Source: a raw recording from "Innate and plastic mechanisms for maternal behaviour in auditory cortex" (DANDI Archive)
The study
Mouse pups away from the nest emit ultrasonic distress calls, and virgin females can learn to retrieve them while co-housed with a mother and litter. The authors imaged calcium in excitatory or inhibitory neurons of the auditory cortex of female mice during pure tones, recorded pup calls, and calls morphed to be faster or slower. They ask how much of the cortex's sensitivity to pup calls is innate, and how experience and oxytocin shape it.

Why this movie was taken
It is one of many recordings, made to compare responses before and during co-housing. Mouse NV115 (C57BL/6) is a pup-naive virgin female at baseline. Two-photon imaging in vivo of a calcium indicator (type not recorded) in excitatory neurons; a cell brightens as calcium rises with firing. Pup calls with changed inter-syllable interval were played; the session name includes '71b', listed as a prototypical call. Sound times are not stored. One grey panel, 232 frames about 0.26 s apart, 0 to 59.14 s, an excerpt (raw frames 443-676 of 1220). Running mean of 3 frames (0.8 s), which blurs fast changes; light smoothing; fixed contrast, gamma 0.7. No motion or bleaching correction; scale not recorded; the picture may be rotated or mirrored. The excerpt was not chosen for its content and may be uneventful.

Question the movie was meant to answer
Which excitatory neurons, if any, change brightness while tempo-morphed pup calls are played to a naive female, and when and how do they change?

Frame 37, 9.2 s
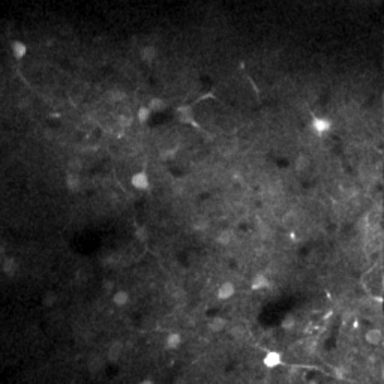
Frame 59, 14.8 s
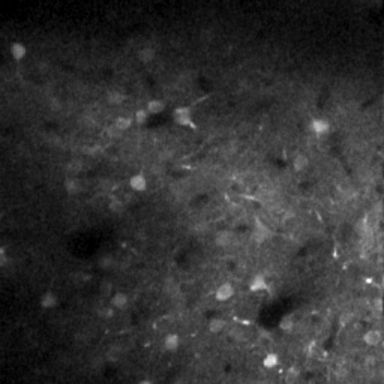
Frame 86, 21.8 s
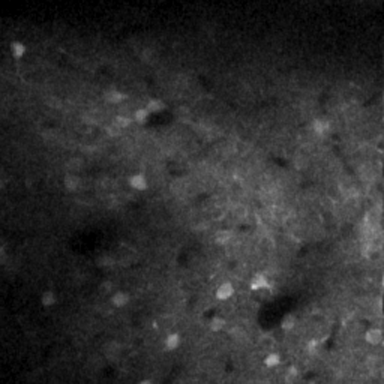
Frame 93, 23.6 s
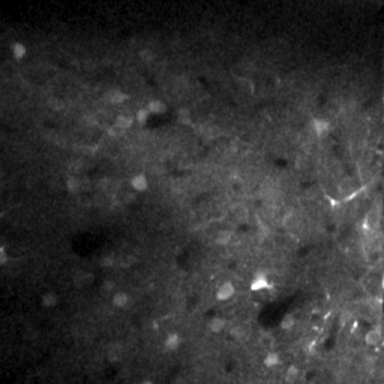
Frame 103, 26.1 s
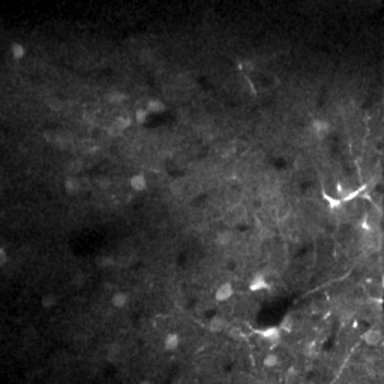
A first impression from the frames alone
A recurring calcium hotspot where a pyramidal dendrite ends, often active without its soma. Frames: the paired varicosities of 3.1 s, the single dot of 9.2 s and the elongated bright dot of 28.7 to 32.0 s occupy the same spot. At 9.2 s the dot is bright while the pyramidal soma is faint; by 10.0 s the soma is visible and its rightward process ends at that spot. At 29 to 32 s the dot stays bright for about 3 s with no clear somatic rise. The notes list these as separate events. Inference: repeated local dendritic calcium, sometimes before somatic firing, or an active axonal bouton passing beside the pyramidal and pear-shaped cells.

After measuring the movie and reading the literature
Flashing dot probably belongs to another neuron
A bright dot beside a nerve cell's branch in mouse auditory cortex flashes repeatedly (five times across two recordings of one field) mostly without that cell, and probably belongs to another neuron lying largely out of the picture, although no image stack exists to prove it.

What cannot be tested comes first: there is no stack or label, so no process can be followed to its cell, and the spot can be examined in only one field of one mouse (1 of 4 other movies opened).

The dot is real. It flashes three times in the main movie, at 3.6, 9.2 and 30.2 s, with dF/F of 1.3 to 2.2 against noise of 0.055, and its fitted centre stays within 1 px. The pyramidal soma and its process are flat in two of the three flashes and rise about 1 s after the second. A second recording of the same field, 705, adds two dot-only flashes at the same place, and one (frame 183) that falls with a rise in the process. Smaller rises of the dot also occur with somatic firing. Across both, 5 of 6 large flashes lack a simultaneous somatic peak.

The claim that the pyramidal dendrite ends at the dot does not hold. When that cell fires strongly the process passes 2-3.5 px below the dot and continues to the right, in both recordings. The dot shows no local peak then. Dot and process correlate at -0.12 in both movies; process and soma, the positive control, at 0.86-0.90. A spine could still behave this way.

I picked sites that co-varied with the dot in the main movie and scored them in 705. Four of five, 41 to 99 px away, held (r = 0.45 to 0.66, each at the floor p = 0.005). The reverse split held for only one of eight. The neighbouring dot B and the process also gained some distant held-out partners, so the test is not specific, and the overall cluster count has p = 0.03. A matched null over other dots was not run.

I infer that the dot is part of a third, mostly out-of-plane neuron, about 60% likely. Shared drive of separate processes gets about 20%, and a local event on the pyramidal dendrite about 17%. Axon or dendrite is undecided. Averaging over 0.8 s and smoothing cannot create the recurrence, but a single optical plane can make a crossing process look attached.

Such dots are common: 161 loci in this movie, 32 recurring. The dandiset record reports no subcellular activity; the paper could not be read. Local dendritic and spine signals in auditory cortex are published, and correlation is already used to flag pieces of one neuron. Nothing new in kind remains. The lesson is modest: nearness in one plane does not assign a flashing dot to a dendrite.

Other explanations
(1) Unrelated processes driven together, by sound or brain state: about 20%. For: sound times unknown; B and the shaft also show distant held-out partners. Against: the pyramidal cell and pear cell nearby do not follow A.
(2) Local spine, spine cluster or branch-point event on the pyramidal dendrite (first reader): about 17%. For: A and B sit close to the bend or fork of that dendrite; a spine would also lie off-axis and could be independent of the soma; event 2 precedes a soma rise and 705 frame 183 coincides with one. Against: partners 41-99 px away, no local peak in the spot's own band during strong somatic firing.
(3) Dendrite of the pear-shaped cell: about 2%. Against: pear soma flat in 3 of 3 main events (0.02-0.03).
(4) Artefact: under 1%. The clip is a 3-frame running mean with 0.6 px smoothing and inverted gamma: it blurs onsets by about 0.26 s each side and enlarges the spot, but cannot make it recur at one place in two recordings or co-vary 41-99 px away. The single optical plane, however, CAN make a crossing process look attached to the dendrite; that is the main weakness of the first reading. The excerpt (raw frames 443-676 of 1220) limits event counts.
Axon versus dendrite is not decided: scale and indicator unknown.

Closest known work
Nearest to my reading: PMC8211867 (opened): dendritic/axonal ROIs likely from one neuron are flagged by pairwise correlation (0.6-0.8). Same logic; differs in species (macaque motor cortex) and in having post-mortem tracing.
Nearest to the first reader's claim: PMC5928246 (opened): local dendritic and single-spine transients in mouse auditory cortex; differs: one electroporated cell, so ownership is known.
PMC6821494 (opened): soma-independent activity about 30% in spines, about 4% in L2/3 dendrite segments, motor cortex.
PMC9233502 (opened): auditory cortex L2/3 dendrites traced to the soma by z-stacks.
PMC8979587 (opened): some L2/3 branches lack spike-evoked calcium, a caution against ruling out ownership by lack of somatic coupling alone.
PMC12121936 (abstract only): grouping ROIs of one neuron is a known difficulty.
Left as new: nothing in kind; only this example.

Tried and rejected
Ownership by the pyramidal dendrite: off-axis centre and mostly uncoupled time course; weakened, not excluded. Ownership by the pear cell: flat. A and B as one beaded axon: A-B onset correlation 0.47 (p=0.019) in main but 0.12 (p=0.15) in 705, with B alone at frame 229 and A alone at 36. The spot signal in frames 40-43 is largely decay of event 2 plus the shaft. The first baseline for the 36.4 s event contained event-3 decay and gave false negative values; redone with frames 104-109. A check failed on a software argument and was rerun as a check. Not run: matched null over other focal spots.

